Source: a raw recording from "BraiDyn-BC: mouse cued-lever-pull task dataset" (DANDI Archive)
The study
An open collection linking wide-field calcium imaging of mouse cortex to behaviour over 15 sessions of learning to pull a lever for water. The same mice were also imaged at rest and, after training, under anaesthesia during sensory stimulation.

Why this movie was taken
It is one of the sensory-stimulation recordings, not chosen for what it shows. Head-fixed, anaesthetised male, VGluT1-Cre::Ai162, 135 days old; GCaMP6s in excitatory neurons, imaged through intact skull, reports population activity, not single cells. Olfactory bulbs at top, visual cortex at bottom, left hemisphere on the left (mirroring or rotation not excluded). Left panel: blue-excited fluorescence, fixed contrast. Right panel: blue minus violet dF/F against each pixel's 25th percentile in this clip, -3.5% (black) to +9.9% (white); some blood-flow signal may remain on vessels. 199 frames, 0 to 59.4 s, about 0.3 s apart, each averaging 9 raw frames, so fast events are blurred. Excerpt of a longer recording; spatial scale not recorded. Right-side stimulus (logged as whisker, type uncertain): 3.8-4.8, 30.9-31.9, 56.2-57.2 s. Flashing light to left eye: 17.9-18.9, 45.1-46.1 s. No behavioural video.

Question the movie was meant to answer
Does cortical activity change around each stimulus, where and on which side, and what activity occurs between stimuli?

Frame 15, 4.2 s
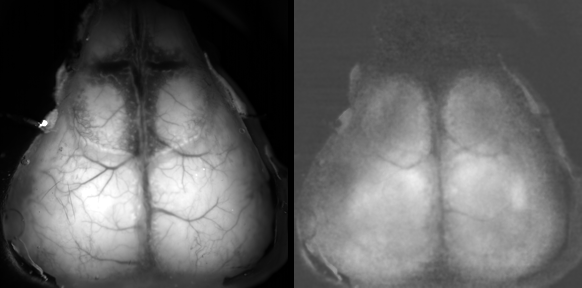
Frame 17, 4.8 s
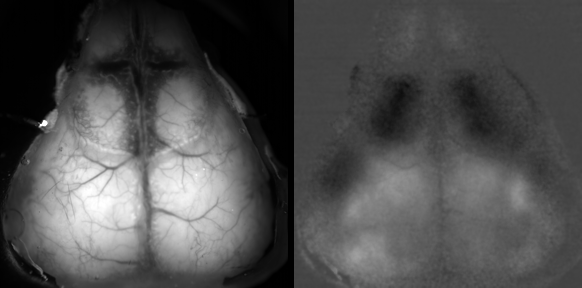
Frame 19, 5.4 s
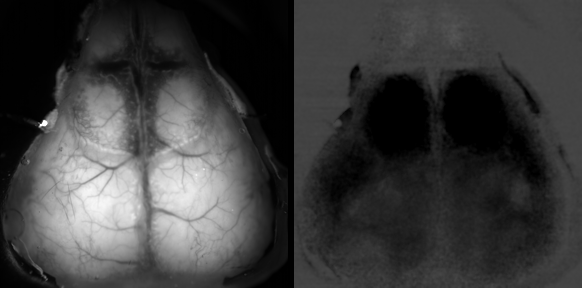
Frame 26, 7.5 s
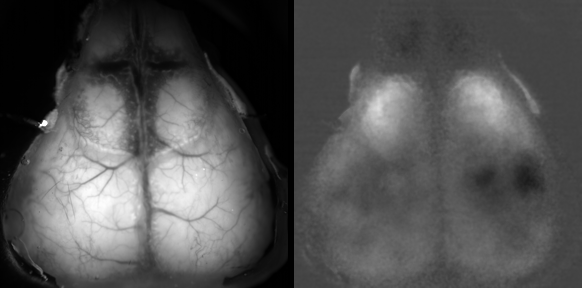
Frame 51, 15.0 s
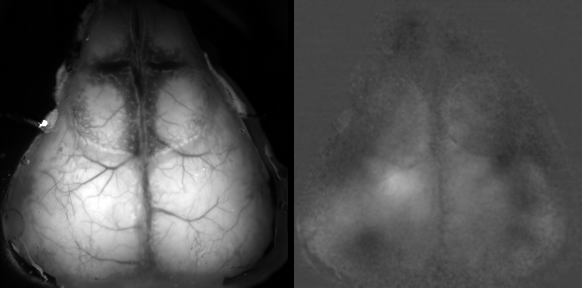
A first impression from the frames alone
A stimulus logged as whisker is followed by left-sided visual activation on all three trials. Frames: after each right-side stimulus the left lateral visual patch gains on the right (4.5-4.8 s, 31.5-33.0 s, 56.7-57.9 s). The gain appears even when the right side led just beforehand (30.3 s, 56.1 s). My notes put it at 2.9-3.9 points, against at most 1.9 in stimulus-free stretches. No comparably consistent left somatosensory response appears. Knowledge: a right visual input would mainly drive left visual cortex. Inference: the stimulus was visual or had a visual component such as an LED or a moving object, the log label is wrong, or touch is gating visual cortex cross-modally. If it is a labelling problem, anyone reusing these sessions as whisker data would be affected.

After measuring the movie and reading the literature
A "whisker" stimulus mainly activates left visual cortex
In two anaesthetised mice, all five right-side stimuli logged as whisker were followed by more activity in left than right visual cortex, and the likeliest but unproven reason is that the stimulus was, or included, light reaching the right eye.

In this anaesthetised mouse, 3 of 3 right-side stimuli logged as 'whisker' are followed by a focal rise in left posterolateral cortex. Left minus right visual signal gains 2.8, 4.4 and 3.1 dF/F points, against at most 2.6 in stimulus-free windows. A map search with no preset region finds the same place, and none of 1454 random triples matches. Raw blue fluorescence shows it too. A second mouse with the same uncertain label, #61, agrees on 2 of 2 trials, although its spontaneous waves are so lopsided that only the region search, not ROI size, separates them from chance. That much is seen.

The cause is not. Neither device, waveform nor full session could be examined. The best account is that the stimulus reached the right eye as light. In #60 the active patch overlaps the one that left-eye light evokes in that hemisphere, and its left-right maps resemble #61's light map turned over (r 0.65-0.82; spontaneous maximum 0.66), not #129's whisker map. #129, described plainly as whisker-pad stimulation, gives the expected left barrel response on 2 of 2 trials and no visual ROI excess. The #60 and #61 clips alternate left light and right stimulus without noise, unlike the published three-modality order.

Several measurements cut against a clean story. #60's own light map, turned over, does not match its right-stimulus maps beyond chance (r 0.17-0.45), so the response is not shown to be a mirror image within one animal; different retinal positions of the two sources could explain that, untested. #61's match to its own light map is common among its spontaneous windows. And #60 has a small left rise of 1.3-1.5 points at x 62, y 212 on 3 of 3 trials, near where #129's whisker response peaks, though the two images are not registered. It is under half the visual change and does not precede it. It could be spread, a higher visual area, or weak touch. A whisker device with a visual side effect therefore remains possible.

Of the first reader's three alternatives, a visual stimulus or component is favoured, a wrong label is likely but unproven, and cross-modal gating is least supported. Strong contralateral response to a monocular flash is established under wide-field imaging (PMC7723052). The source paper reports left barrel activation to whisker stimulation, from first sessions only. What remains is a caution for two sessions that the record already marks uncertain: do not pool them as whisker data before checking. Full-session averages registered to the atlas, and the stimulus waveform (a 10 Hz train would mark the LED), would settle it.

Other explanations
1. Real whisker stimulus with an incidental visual cue (actuator or nozzle moving near the right eye, indicator light), about 12%. For: small left rise at x 62, y 212 in #60 on 3 of 3 trials. Against: it is less than half the visual change, does not precede it, may be spread or a higher visual area, and has no counterpart in #61 (barrel region worst-trial p 0.61). Registration to the atlas would be needed to decide.
2. Cross-modal drive of visual cortex by touch, about 7%. For: same small rise; whisker stimulation reaches multisensory and higher visual areas in anaesthetised mice (PMC10943206). Against: the visual change is the larger; #129 whisker trials show no visual ROI excess, although a search of the visual region in #129 finds a weak consistent left excess at x 49, y 220, beside the barrel response (worst-trial p 0.03), probably its edge.
3. Chance coincidence with spontaneous waves, about 6%. For: large asymmetric waves, especially in #61; spontaneous 23.7 s event. Against: 3 of 3 trials exceed the null maximum in #60 and a second mouse agrees in side and place.
4. Stray light, blood flow or processing, about 3%. Against: background outside the brain unchanged (at most 0.04 grey levels) and the raw blue panel shows it. Violet alone not inspected.
5. Mirrored image or swapped channels, about 2%. Against: #129's right whisker response is on the left; #61's left-eye light is right-dominant on 3 of 3 trials.

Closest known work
Nearest: PMC7723052 (opened in passages): monocular LED flash in awake Thy1-GCaMP6s mice gives strong contralateral and weak ipsilateral visual responses under wide-field imaging. Same contralateral pattern; differs in being awake and with a known stimulus.
PMC12307678 (source, opened in passages): reports left-eye light to right VISp and right whisker to left barrel; does not report a whisker-logged stimulus giving left visual activation.
PMC10943206 (opened in passages): whisker stimulation in ketamine/xylazine mice activates somatosensory and multisensory visual areas on fMRI; here visual activation dominates instead.
PMC12436497 (opening only, a check, not opened): visual and whisker maps correspond in area RL; relevant to the small rise at x 62, y 212 if that is higher visual cortex.
What is left as new is only the doubt about the stimulus label in two sessions, and the record itself already marks it as uncertain.

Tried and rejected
Stray light: no background step. Duplicate frames: none; high-end clipping 0.02%, low-end about 1.3%, which could compress the lowest values but not create the left rise. ROI placement: three radii by three windows and a region search. Withdrawn after testing: 'near mirror image of the left-eye light response' (fails against #60's own light maps); 'no somatosensory response' (small consistent rise in #60); #61's map match as independent support (not unusual among its spontaneous windows). Left-eye light in #60 is not clearly lateralised early (L-R +1.5, -0.8). Could the rendering have produced it? Averaging 9 raw frames blurs timing to 0.3 s and cannot resolve a 10 Hz response or barrel-to-visual order; one-photon imaging adds spread, so the small barrel-side rise may be scatter; the 25th-percentile baseline cancels in pre/post differences apart from per-pixel scaling; blue minus violet is not the source, as raw blue shows it. The excerpts (3, 2 and 2 relevant trials) limit the counts. Literature searches found no report or correction of this label.

